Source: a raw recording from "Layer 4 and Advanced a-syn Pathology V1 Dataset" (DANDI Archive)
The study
Alpha-synuclein preformed fibrils, which seed Lewy-like aggregates, were injected into mouse primary visual cortex (V1), and neuronal calcium was imaged there in vivo: layer 4 at 3-6 months after injection, and another mouse line at an advanced stage of pathology.

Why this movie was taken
It is one of many recordings collected to follow V1 activity; it was not chosen for what it shows and may be uneventful. It is a spontaneous activity run in live Scnn1a-Cre:GCaMP8s mouse 1419, 3 months after injection; the file does not say whether fibrils or control. Two-photon imaging of GCaMP8s, mainly in layer 4 excitatory neurons; it brightens when they fire and does not label aggregates. Left: fluorescence, fixed contrast. Right: same field, dF/F against each pixel's 30th percentile in the clip, 0% black to +93% white; fine speckle is noise, embossed edges are tissue motion. Excerpt of raw frames 477-1076 of 3000 (10 Hz), 4 averaged per frame, so about 0.4 s apart, 0-59.6 s; brief events are blurred. Rigidly aligned and smoothed; bleaching uncorrected. Depth and scale not recorded; orientation may be rotated or mirrored.

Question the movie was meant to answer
What spontaneous calcium activity, if any, do the labelled V1 neurons show during this minute, and where and when?

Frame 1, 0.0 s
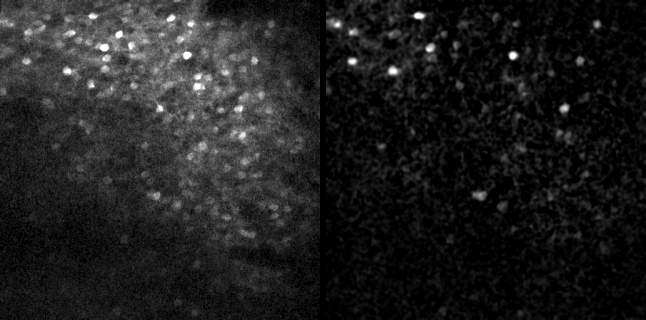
These are mainly layer 4 excitatory neurons of primary visual cortex, the main cortical recipients of visual thalamic input, which they pass on largely to layer 2/3. They also excite one another and are restrained by local inhibitory cells, so they fire without any imposed stimulus. Each spike opens voltage-gated calcium channels; calcium binds GCaMP8s, which brightens within tens of milliseconds and fades more slowly, so a glowing soma reports recent firing. Alpha-synuclein fibrils could disturb this balance through synaptic damage or altered excitability, but whether this mouse received them is not stated, and aggregates are unlabelled.

The labelled somata crowd into a curved band, with few beside it, probably because the flat imaging plane cuts obliquely through layer 4. The sharply dark notch bordering the band is perhaps a vessel's shadow.

The network is already sparsely active: about a dozen scattered somata stand above their own baselines, most strongly in the band's densest stretch, plus a weaker pair at its inner edge, while most neighbours stay near baseline. Some bright somata show little dF/F, so their brightness reflects a high baseline, from strong expression or sustained calcium, rather than a current transient. One frame cannot show whether the active cells began firing together.

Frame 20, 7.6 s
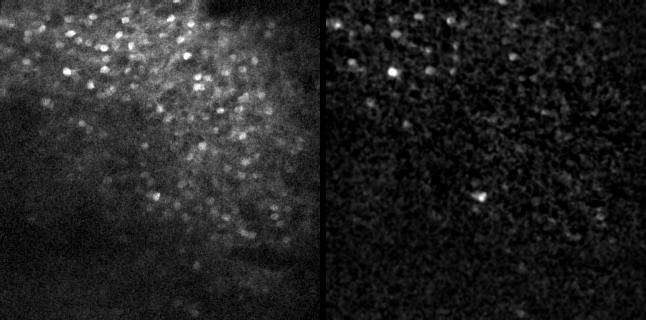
Several layer 4 neurons fire persistently for seconds and then wind down on separate time courses, so this is sustained, asynchronous activity in a few cells rather than one shared burst. Two dense-band somata stay strongly above baseline until about 5 s and decline gradually from 5.6 s to 7.6 s, a third weakens from 2.8 s and partly recovers at 6.0 s, and a fourth stays raised throughout. Fluorescence of this sensor half-decays in about 0.14 s (median) after visual responses in mouse V1 (PMC10060165), so these cells probably kept spiking and slowed down rather than stopping at once.

An outer-band neuron wanes by 2.4 s and recovers at 3.2-5.2 s, while another farther out is raised from 0.8 s to about 5 s, strongest near 2.8 s. Only an inner-edge soma glows briefly, around 1.2 s. One more dense-band neuron dips at 1.2 s, recovers, sags and jumps near the top of the dF/F range by 7.2 s, while one of the inner-edge pair brightens from 5.2 s.

Neighbours rising while others fall argues against tissue movement and suggests each cell's own mix of recurrent input and inhibition. The clearest diffuse rise, at 7.2 s, precedes a slight tissue shift and could be neuropil activity or movement.

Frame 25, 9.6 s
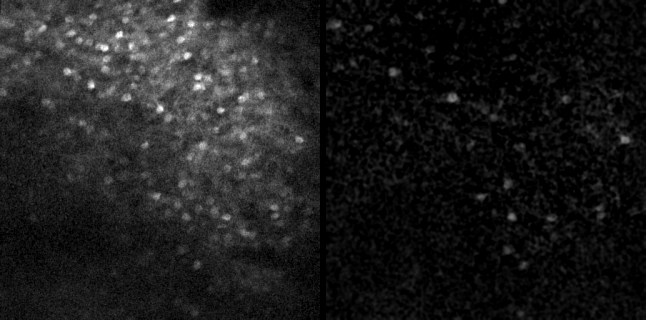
The set of active layer 4 neurons is turning over: firing wanes in the dense stretch while a loose group switches on farther along the band. The strong dense-band neuron and the bright cell of the inner-edge pair both hold until 8.0 s, then decline stepwise to weak signals by 9.6 s. Fading this gradual suggests that spiking thinned out or stopped while calcium was cleared and GCaMP8s released it. Several weaker dense-band cells also drop toward baseline.

From 8.0 to 8.8 s, about four somata near the inner side of the band's far arm rise modestly and are still elevated at 9.6 s. Their close onsets hint at shared input, though chance overlap is possible with so few cells. Another inner-edge neuron peaks near 8.8 s and fades, probably a short burst. By 9.6 s, two widely separated somata, one at each margin of the band, have newly brightened, so activity is not sweeping through as a wave.

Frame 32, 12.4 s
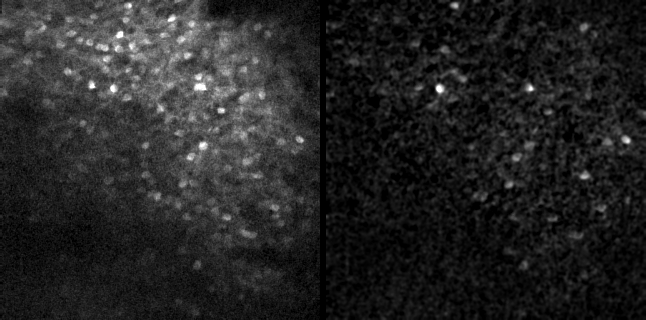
The layer 4 network passes through a brief lull and then recruits a partly new set of cells. By 10.4 s most of the far-arm group has weakened, but one member rises again by 11.2 s and stays up through 12.0 s. The two margin cells part ways: the inner one holds until 11.2 s and then fades, while the outer one falls near baseline by 11.2 s and relights at 11.6 s, probably a second bout of spiking. A soma at the field's edge, beyond the dense stretch, builds from 10.4 s, peaks around 11.6-12.0 s and wanes.

The sharpest change comes last: two well-separated neurons, one in the dense stretch and one nearer the middle of the band, are modestly raised at 12.0 s and flare together by 12.4 s, as expected if both spike strongly, and several weaker outer-band cells also rise. Shared input could explain this, but one coincidence is weak evidence. A faint diffuse rise since 10.4 s, clearest in the outer band, may be neuropil activity, though a slight focal shift could mimic it.

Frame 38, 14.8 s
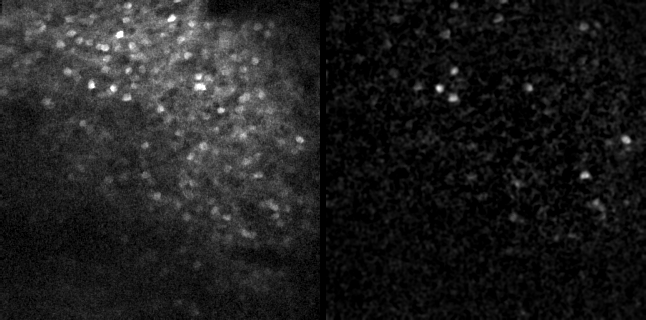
The two neurons that flared together at 12.4 s part ways, so their shared onset did not become a shared episode. The mid-band one fades stepwise over about 2 s and rises again at 14.8 s, so its spiking probably thinned out and resumed. The dense-band one stays near its peak until 14.4 s before declining, so it probably kept spiking.

Beside the sustained cell, two neighbours join in turn: one climbs from 12.8 s and is strongest near 14.0 s, while the other, the inner-margin cell, is only faint until it rises at 14.0 s and peaks at 14.4 s. Local excitation or common input may favour this trio, but onsets spread over more than a second are far too slow for a single synaptic relay, and a diffuse rise at 14.0-14.4 s adds a little to the last one.

Independently, an outer-band neuron climbs to near the top of the dF/F range at 13.2-13.6 s, then wanes. The outer-margin cell drops by 13.2 s and relights at 14.8 s, a further bout that suggests intermittent firing. Most other cells remain near baseline.

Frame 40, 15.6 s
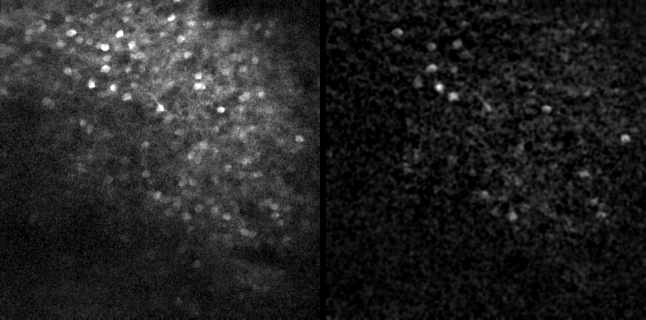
The dense stretch of layer 4 is recruiting another local group while parts of the previous one weaken. Of the three close neighbours, two remain clearly elevated and probably still spike, while the third declines to a weak signal by 15.6 s. About four other somata nearby are raised by then; one is already faintly up at 15.2 s as a ring, as expected of GCaMP8s largely excluded from the nucleus. Common drive or local excitation could favour this cluster. Elsewhere, the outer-band neuron that peaked at 13.2-13.6 s keeps weakening stepwise, whereas the outer-margin cell stays active.

At 15.6 s an inner-edge neuron brightens together with a thin process that runs straight from it, probably its dendrite. Spikes invading the dendrite could raise calcium there, but slight tissue movement could equally have brought the process into focus. A diffuse rise across the band appears at the same moment, so it may be neuropil activity or the same shift. Several somata move slightly and show one-sided edges, so I treat the weakest new onsets as provisional.

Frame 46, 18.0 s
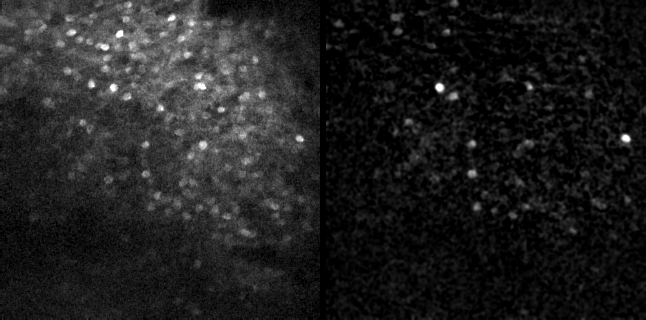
Firing in layer 4 now concentrates in a few persistent neurons as most of the recent cluster falls quiet. The brightest dense-band cell at 15.6 s dips at 16.0 s, then climbs from 16.8 s to its strongest level by 18.0 s. The outer-margin cell holds a steady level from 15.6 to 17.2 s and steps up close to the top of the dF/F range at 17.6 s. Such climbs suggest that calcium from repeated spikes is summating. Both are strongest at 18.0 s, which could reflect shared input, but their climbs begin at different times and two cells cannot establish it; the dense-band cell's immediate neighbour stays only moderately raised.

The inner-edge neuron and its thin process fade together by 16.8 s, compatible with a brief soma-dendrite transient, though a focal shift remains possible. The diffuse rise peaks in the outer band at 16.4 s and is gone by 16.8 s.

Farther along, one far-arm cell peaks around 16.0-16.4 s and wanes. Two inner-edge somata then switch on in sequence, one faintly from 16.8 s and the other from 17.6 s; both are clear by 18.0 s.

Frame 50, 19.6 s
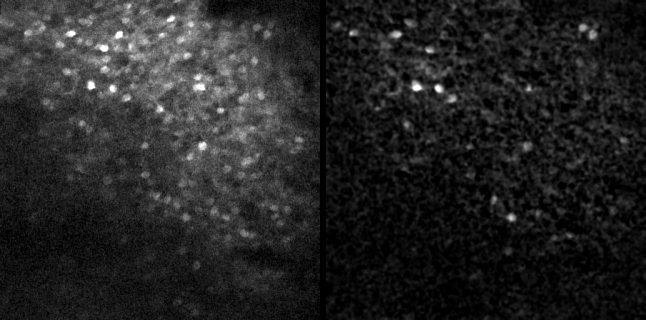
Firing in layer 4 hands over again: the cells that dominated at 18.0 s decline separately while the dense stretch recruits new ones. The outer-margin cell falls steadily to near baseline by 19.6 s, as expected if spiking stopped and calcium was cleared. The brightest dense-band neuron weakens only partly over the same time, so it probably keeps spiking; both were strongest at 18.0 s, yet they do not switch off together. Its close neighbour peaks at 18.4 s, dips at 18.8 s and then holds a moderate level, just as a neighbour on its other side, faint at 19.2 s, flares by 19.6 s. Such staggered peaks could reflect local interactions or partly shared input.

The two inner-edge somata both fade after peaking around 18.0-18.4 s. Two somata in the dense stretch build from about 18.8 s, and a far-arm cell grows. At 19.6 s two adjacent cells near the dark notch brighten as a diffuse rise spreads across the band; a slight focal shift could contribute, so that pair is provisional.

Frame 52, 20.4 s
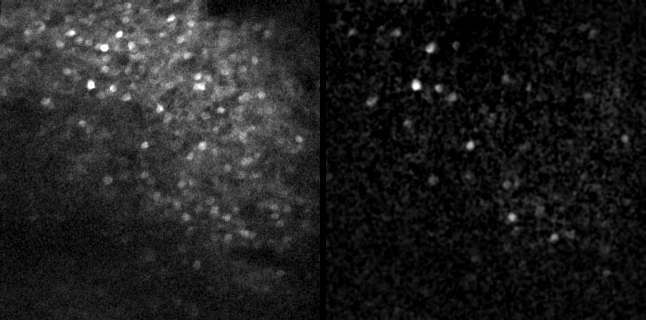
Layer 4 firing stays sparse and shifts toward the band's inner edge, while several earlier cells fall quiet. In the row of three dense-band neighbours, the end cell stays strong through 20.4 s, too long for one brief transient, so it probably keeps spiking. The middle cell fades stepwise, as expected once spiking slows and calcium is cleared, and the third dims slightly. Another dense-band neuron strengthens again at 20.4 s.

At 20.4 s an inner-edge soma, only faint before, brightens sharply, and a far-arm cell brightens beside one that has been active since 19.6 s; both newcomers have probably just begun to spike. A third inner-edge cell had been building since 20.0 s, and a few weaker ones rise nearby. Shared input could link these separated cells, but a slight change in focal plane could add to the weak rises.

The pair near the dark notch fades with the diffuse rise by 20.4 s, so a focal shift remains as plausible as brief firing.

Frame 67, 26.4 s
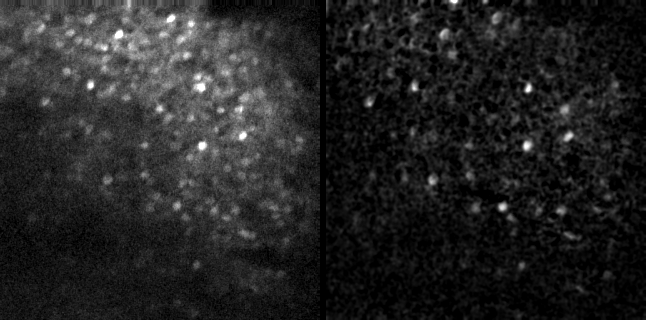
Layer 4 firing passes from the dense stretch and inner edge to a new set of neurons in the middle and outer band. The inner-edge soma that switched on at 20.4 s peaks at 21.2-22.0 s and is still fading at 24.4 s, as expected of repeated spiking. In the row of three neighbours, the third cell flares at 22.4 s as the end cell weakens, so the row again peaks cell by cell. The outer-margin cell fires another bout, strongest around 22.8 s.

An outer-band neuron then flares as a ring at 24.0 s and largely fades by 25.6 s, just as two mid-band cells and a close outer neighbour rise. The mid-band pair is strong by 26.4 s, another outer cell joins, and a far-arm cell peaks. Shared input may contribute, but onsets are staggered. From 24.0 to 25.6 s the fine structure of the tissue differs more from its usual pattern than at any other time, so a change of imaging depth is likely and weaker onsets then are provisional. The diffuse rise at 26.4 s comes as that pattern partly returns, so it too may be movement.

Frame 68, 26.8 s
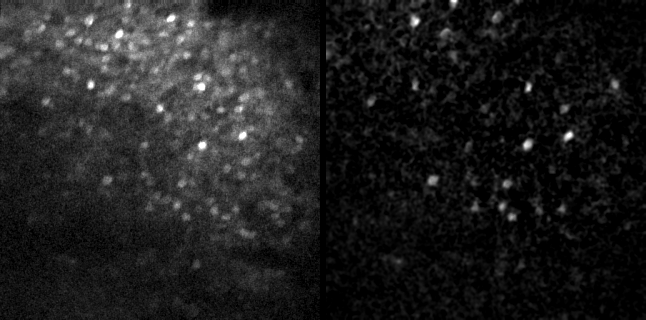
The diffuse rise collapses within 0.4 s, but several layer 4 neurons stay bright through it, which separates genuine firing from the provisional changes. The two strong mid-band cells remain well above baseline, and an outer-band neighbour that joined by 26.4 s strengthens further, so calcium in these cells does not simply follow the background and they probably kept spiking. The other close outer cell weakens, as do two inner-edge somata and many faint onsets. Brief neuropil activity or a return of the focal plane could both explain that shared loss.

New firing appears in separate places: a dense-band soma near baseline at 26.4 s flares by 26.8 s, and a cell at the outer margin brightens. In the far arm, the peak cell fades as two nearby somata rise. This looks like another local handover, although slight residual movement could contribute to the weaker changes there. An inner-side neuron stays steadily active.

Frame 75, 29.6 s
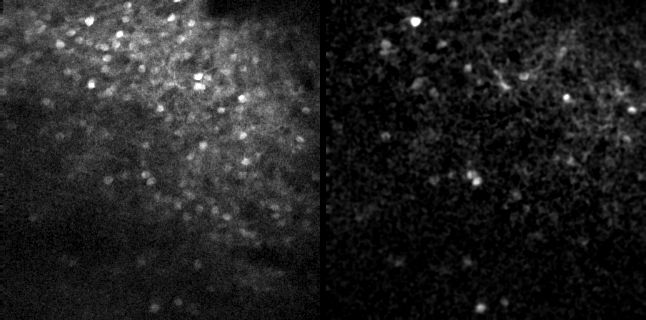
Layer 4 firing hands over again, from the middle band and far arm to separate cells elsewhere. The two strong mid-band cells and their close outer neighbour fade over about 2 s, the neighbour holding longest. The far-arm group stays up through 28.0 s, then weakens by 28.8 s. The dense-band soma that flared at 26.8 s remains strong, dips near 28.8 s and is bright again at 29.6 s, so it probably keeps spiking.

Two touching inner-edge somata become clear by 28.8 s and strengthen together; shared input could explain this, although signal may mix between such close cells. Two isolated neurons beyond the band also brighten, one clearest at 28.8 s and the other by 29.6 s.

Two outer-band somata flare at 29.6 s, as filamentous neuropil brightens around them. A branched process, probably a dendrite, brightens most then, after the soma beside it has faded from its 28.0 s peak. It may therefore belong to another cell, or a slight focal shift may have brought it into view.

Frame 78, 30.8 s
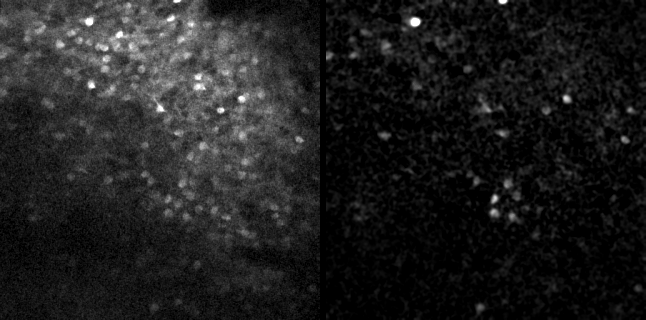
Layer 4 firing now concentrates in a tight local group on the inner side of the far arm. Three neighbouring somata there, near baseline at 29.6 s and at most weakly raised at 30.0 s, are clearly up by 30.4 s, and two more join beside them by 30.8 s. The diffuse background is no higher meanwhile, so a general rise cannot explain them. Shared input or mutual excitation could recruit such a group, but one cluster among many handovers does not rule out chance.

The touching inner-edge pair fades over the same second, one cell ahead of the other, so their signals are not wholly mixed. The two outer-band somata diverge: one stays strong and the other wanes as a nearby cell brightens. The dense-band soma keeps firing, and a cell beside the dark notch becomes strong.

The branched process and surrounding neuropil fade by 30.4 s, too briefly to separate activity from a focal shift. At 30.8 s an inner-edge neuron brightens with a thin process, probably its dendrite, though slight movement could contribute.

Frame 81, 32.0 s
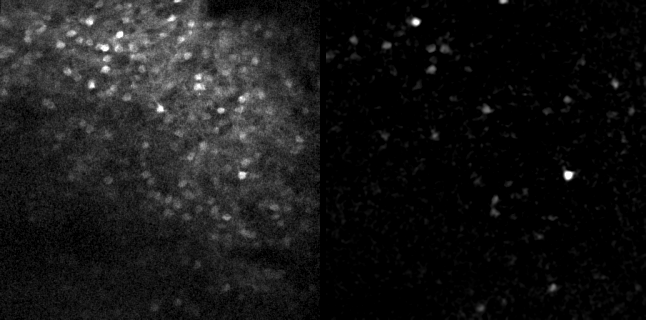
Layer 4 firing passes from the far-arm cluster to one intensely active neuron and, briefly, a new dense-band group. A soma in the outer part of the band, near baseline at 30.8 s, reaches the top of the dF/F range by 31.2 s and stays there through 32.0 s. So abrupt and local a jump fits a strong burst of spikes, probably with continued firing, although clipping hides its true peak and any early decay.

In the dense stretch, two somata with a fainter cell between them brighten by 31.2 s and another neighbour joins by 31.6 s, but all are weaker by 32.0 s, the strongest by more than half. Local shared drive is possible, but their rise accompanies a diffuse one at 31.2 s and their fade accompanies a dimming of the whole field, so the weaker members are provisional. The far-arm group fades unevenly at the same time.

The inner-edge neuron's soma and process strengthen together at 31.2 s; the process then fades while the soma remains raised. This supports real firing, though movement may still affect the process. The persistent dense-band neuron keeps firing, and an isolated cell beyond the band brightens by 32.0 s.

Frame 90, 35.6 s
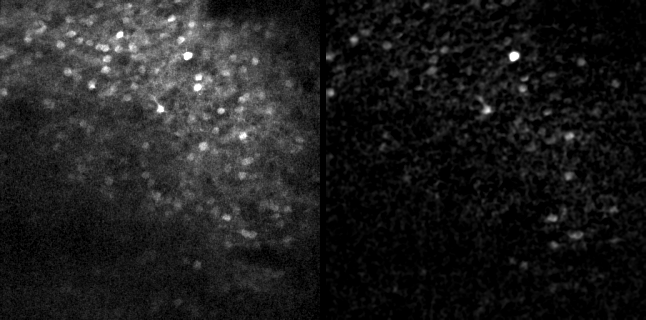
Layer 4 firing passes from the intensely active outer-band neuron to one near the dark notch, across the dimmest stretch of the minute. By 32.8 s fluorescence has fallen about a tenth below its usual level everywhere, even where few cells are labelled, so quieter neuropil alone is unlikely; a depth or brightness change may also weaken cells. The outer-band cell declines stepwise after 32.0 s and is only weakly raised by 35.6 s, longer than either that dip or GCaMP8s decay, so its spiking probably tapered. The neuron near the notch, barely raised at 33.2 s, climbs to the top of the dF/F range by 34.8 s, far more than the field's recovery, as expected if calcium from repeated spikes summates.

In the dense stretch, the local group has largely faded by 32.8 s and the persistent neuron falls quiet by about 34.4 s. Another soma there flares at 33.2 s and is faint by 34.4 s, a short burst.

From 34.4 s an inner-edge neuron relights and its thin process is clear with it by 35.2 s, probably the same pair as at 30.8 s; this repeated pairing strengthens the dendrite reading. Several far-arm cells also rise by 35.6 s, but diffuse signal has grown too, so these weaker onsets stay uncertain.

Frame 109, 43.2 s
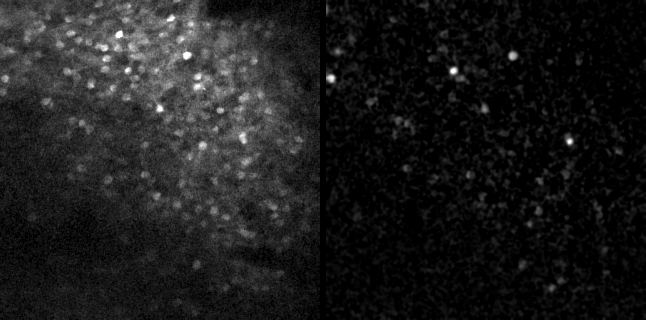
Layer 4 firing now combines a few long-active neurons with briefer groups that replace one another. The neuron near the dark notch stays near the top of the dF/F range through 36.8 s, drops by 38.0 s and then holds a lower but still strong level to 43.2 s. GCaMP8s decay alone could not sustain that, so it probably keeps spiking at a lower rate.

The inner-edge neuron dims at 36.8 s, then soma and process brighten together at 37.6-38.0 s. Both remain raised at 39.2 s after the diffuse rise has gone, further favouring a dendrite over a focal shift; the soma finally falls quiet after 42.4 s.

At 38.0 s an outer-margin cell jumps from faint to the top of the dF/F range, a strong burst that holds for over a second before fading by 40.8 s. Several dense-band somata rise with it and mostly fade by 40.8 s, when one dense-band neuron and separate inner-side cells peak instead. An outer-band neuron is strong at 39.2 s, weaker at 40.8 s and strong again by 42.0 s, suggesting repeated bouts. Another dense-band soma is strong by 41.6 s and persists, while one at the field's edge joins at 43.2 s.

The far-arm rises at 35.6 s mostly vanish with the diffuse signal by 36.8 s, so they remain provisional.

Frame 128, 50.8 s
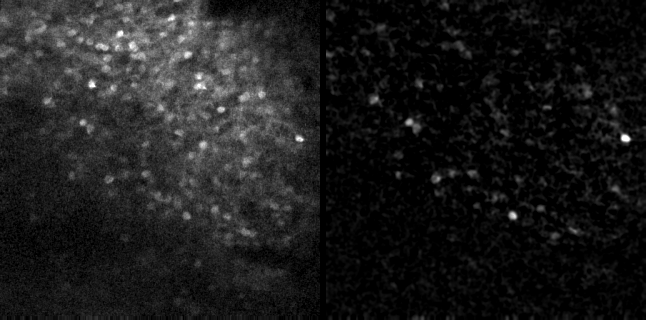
Layer 4 firing passes from the dense and outer band to the middle band, then to the far arm and both margins. The cell near the dark notch, the dense-band soma and the field-edge cell fade from 43.6 s, while the outer-band neuron holds until 44.4 s and drops by 45.6 s, ending its bout. An inner-margin soma flares at 43.6-44.0 s, wanes by 47.2 s and returns weakly from 48.4 s.

Two mid-band neurons rise at 45.6 s, are weak at 48.4 s and rise again at 49.6 s. This repeat hints at shared input, though the first rise accompanies a diffuse one. On the far arm's inner side, one soma peaks at 47.2 s; its neighbour is up by 48.4 s and strengthens to 50.8 s, another local handover.

Most of the band is quiet at 48.4 s. By 50.8 s an outer-margin neuron, only faint at 49.6 s, reaches the top of the dF/F range, consistent with a strong burst. An inner-side pair is also active, but weak, one-sided signals elsewhere may reflect movement.

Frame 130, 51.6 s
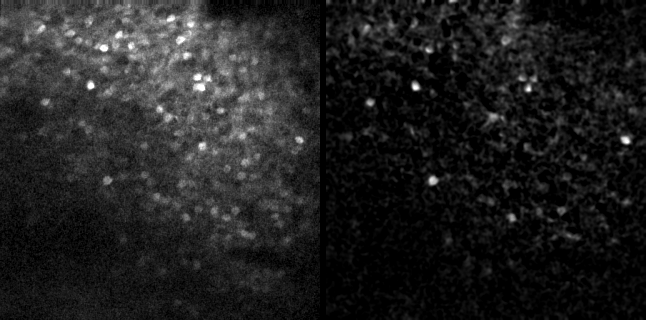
Layer 4 firing shifts again within 0.8 s, from the inner-side pair and the far arm to isolated neurons along the inner side of the band. The pair fades together and is almost gone by 51.6 s, while the far-arm soma wanes, as expected once spiking slows and calcium is cleared. A separate inner-side neuron, only moderately raised at 50.8 s, strengthens steadily, and an inner-edge soma climbs to a strong signal; in both, calcium from repeated spikes is probably summating. The outer-margin neuron dims only slightly, so it probably fired beyond its initial burst.

At 51.6 s a tight mid-band trio and a star-shaped signal, perhaps a soma with proximal dendrites, also appear. Local shared drive could recruit the trio, but the tissue has shifted slightly and diffuse signal has risen, strongest in the dense stretch. A focal change could therefore contribute, and these onsets are provisional.

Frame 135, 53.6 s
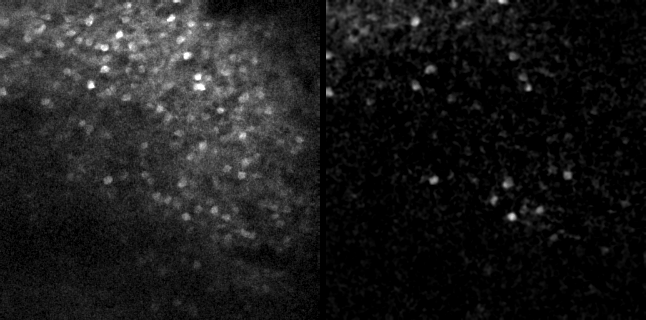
Layer 4 firing moves from isolated neurons to a loose far-arm group and a few dense-band cells. Several far-arm somata rise from about 52.8 s, one reaching its peak by 53.2 s, while an already active member strengthens and another neighbour joins by 53.6 s. They stay raised as the diffuse signal around them collapses, so local firing explains them better than background or a focal shift; shared drive could recruit them, though onsets are staggered.

The mid-band trio does not behave as a unit: one member intensifies to a peak at 52.4 s and then weakens by 53.6 s without reaching baseline, confirming real firing there, while the other two stay weak. The star-shaped signal is nearly gone by 52.4 s and remains unconfirmed. The outer-margin neuron declines over about 2 s to baseline, and the strong inner-side neuron holds until 52.8 s before weakening, as expected when spiking slows.

In the dense stretch, one soma flares at 52.4 s and is weak by 53.2 s, probably a short burst, just as a close neighbour takes over. A soma at the field's edge jumps to the top of the dF/F range at 52.4-52.8 s, but the tissue had just shifted, so movement may have helped bring it into view.

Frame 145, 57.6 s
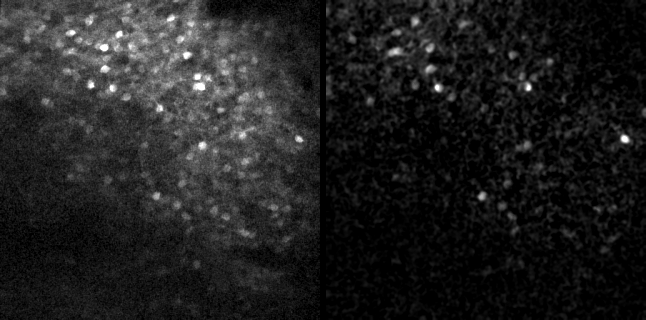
Layer 4 firing contracts from the loose far-arm group to a few strongly active neurons, and then a dense-band cluster joins. Most far-arm somata weaken by 54.4 s. Their brightest member fades more gradually, while another on the inner side strengthens by 56.4 s and stays active, a further local handover.

Near the dense stretch's inner edge, two neighbours brighten at 54.4 s. One dims from 55.6 s, whereas the other intensifies and remains strong to 57.6 s. The strongest member of the mid-band trio, weakened at 53.6 s, recovers by 54.4 s and stays bright throughout. Both persistent cells outlast normal GCaMP8s decay, so they probably keep spiking. The outer-margin neuron relights at 55.6 s, is strong by 56.0 s and stays so to 57.6 s, a second bout with probably continued firing.

From 56.8 s, several dense-band somata rise together. Shared local drive is plausible, but diffuse signal grows there too, so neuropil activity or a focal shift could contribute to the weaker onsets.

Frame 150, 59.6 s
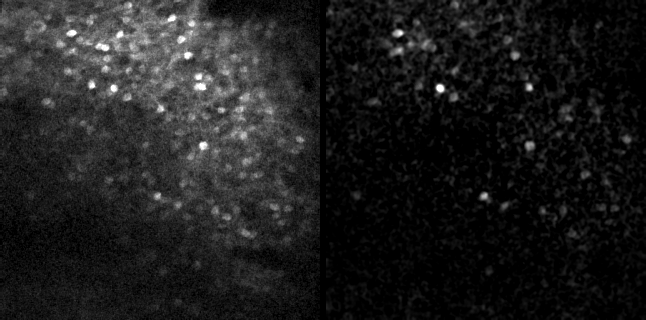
Layer 4 ends the minute as it began, with a few persistent neurons firing while others replace one another. The strong neuron at the dense stretch's inner edge climbs to the top of the dF/F range by 58.0 s and stays high, so it probably keeps spiking; a close neighbour becomes moderately active. The inner-side neuron peaks at 58.4 s and wanes, while the mid-band one persists. The outer-margin cell holds until 58.4 s, then declines to a weak signal by 59.6 s, as expected once spiking slows.

The dense-band cluster breaks up: two members weaken by 58.8 s as another small group rises, and one early member flares anew at 59.2 s. That flare outlasts the falling diffuse signal, which favours real firing. A mid-band soma also strengthens, though a slight tissue shift at 59.2 s could contribute. The inner-edge dense-band neuron, its neighbour, the mid-band cell and the outer-margin cell had all been active between 12 and 20 s, so activity returns to some of the same cells.

Across the minute, activity was sparse and mostly asynchronous, with local handovers but no clear network-wide burst or travelling wave. Without the treatment identity or a control, none of this can be attributed to alpha-synuclein.

